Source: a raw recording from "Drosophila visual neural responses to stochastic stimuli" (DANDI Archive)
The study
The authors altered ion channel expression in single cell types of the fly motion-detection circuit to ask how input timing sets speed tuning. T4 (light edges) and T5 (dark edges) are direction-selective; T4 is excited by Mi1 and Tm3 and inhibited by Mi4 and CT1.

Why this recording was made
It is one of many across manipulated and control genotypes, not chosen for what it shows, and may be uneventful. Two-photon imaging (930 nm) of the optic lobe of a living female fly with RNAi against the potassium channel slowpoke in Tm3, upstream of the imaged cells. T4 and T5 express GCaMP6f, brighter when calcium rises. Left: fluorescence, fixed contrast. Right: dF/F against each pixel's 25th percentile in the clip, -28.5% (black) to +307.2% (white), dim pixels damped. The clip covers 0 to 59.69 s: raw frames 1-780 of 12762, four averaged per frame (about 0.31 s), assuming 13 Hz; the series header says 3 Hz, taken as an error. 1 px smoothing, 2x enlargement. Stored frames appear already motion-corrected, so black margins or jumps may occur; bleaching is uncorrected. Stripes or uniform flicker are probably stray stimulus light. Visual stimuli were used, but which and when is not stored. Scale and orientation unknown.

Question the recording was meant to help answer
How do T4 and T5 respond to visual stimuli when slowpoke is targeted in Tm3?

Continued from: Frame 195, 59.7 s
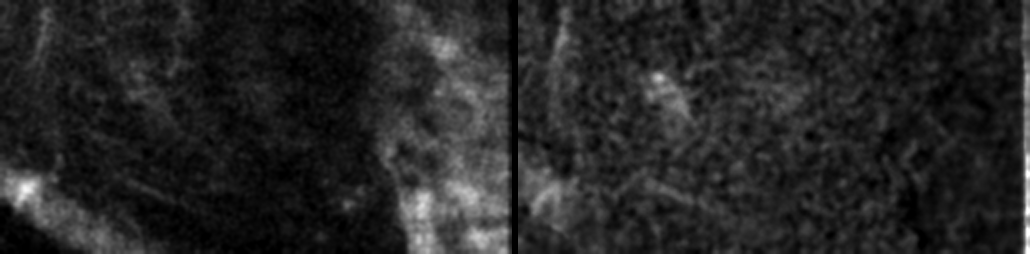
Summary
T4 neurons compare excitation from Mi1 and Tm3 with differently timed inhibition, becoming direction selective, and with T5 send axons to the lobula plate. Tm3 slowpoke knockdown could alter that excitation. The bright neuropil is probably lobula plate and the far band perhaps T4 dendrites, though orientation is unknown.

Five waves of calcium pass through the fibre zone, near 10.5–12.9, 22–25, 33–36, 46–48.5 and 57–59.7 s, with quiet between, as at 20.9 and 43.4 s. Neighbouring neurites light one after another, each where it lies, while the neuropil stays nearly still. The first, second and fifth waves run away from the neuropil's bright end; the third and fourth run the other way. The first, third and fifth come as a faint haze, probably stray stimulus light, rises; the second and fourth as it falls. This fits a light edge and a dark edge, each moving one way and then the other, with T4 answering the light edges and T5 the dark ones. The outer end of the far band about doubles in the light-edge waves and changes by about 10% or less in the others. Terminals respond too, by about 20–40% at 12.3–12.9 and 33.8–34.2 s and by about 10–14% in the dark-edge waves. The spots at 0.0 s were mostly displaced tissue.

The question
The cells do respond, apparently to moving edges, with Tm3 slowpoke targeted, but this clip cannot show what the knockdown changes. Stimulus times, speeds and directions are only inferred from the haze, one direction of travel is sampled once or twice, and T4 and T5 are separated only by the sign of the haze change. Control flies show the same haze and also respond near 8–13, 32–37 and 56–60 s, but their planes and brightness differ, so response size and speed tuning cannot be compared. Quiet stretches probably reflect an unchanging display.

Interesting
1. The wave at 58.8–59.4 s repeats the one at 10.8–11.4 s frame for frame, 48.0 s later, and six flies share the haze. I am confident that a timed stimulus drives the waves, and less sure of its exact form. The stimulus log would settle this.

2. The far band lights at its inner part before its outer end at 33 and 57–59.7 s, and weakly at 9.5 before 12.0 s, even though the order in the fibre zone reverses between these waves. T4 axons keep their order between medulla and lobula plate [PMC6797552], so crossing cannot explain it. Different T4 subtypes, the angle of the section or the stimulus layout might. Volumetric imaging with known edge directions would test this.

3. Single spots in the fibre zone decay in about 0.3 s, whereas terminals take two to three seconds after 12.9 s. Terminals may pool many cells with staggered timing, or clear calcium more slowly. My confidence is low; single-cell labelling would separate these. These times also assume the 13 Hz rate.

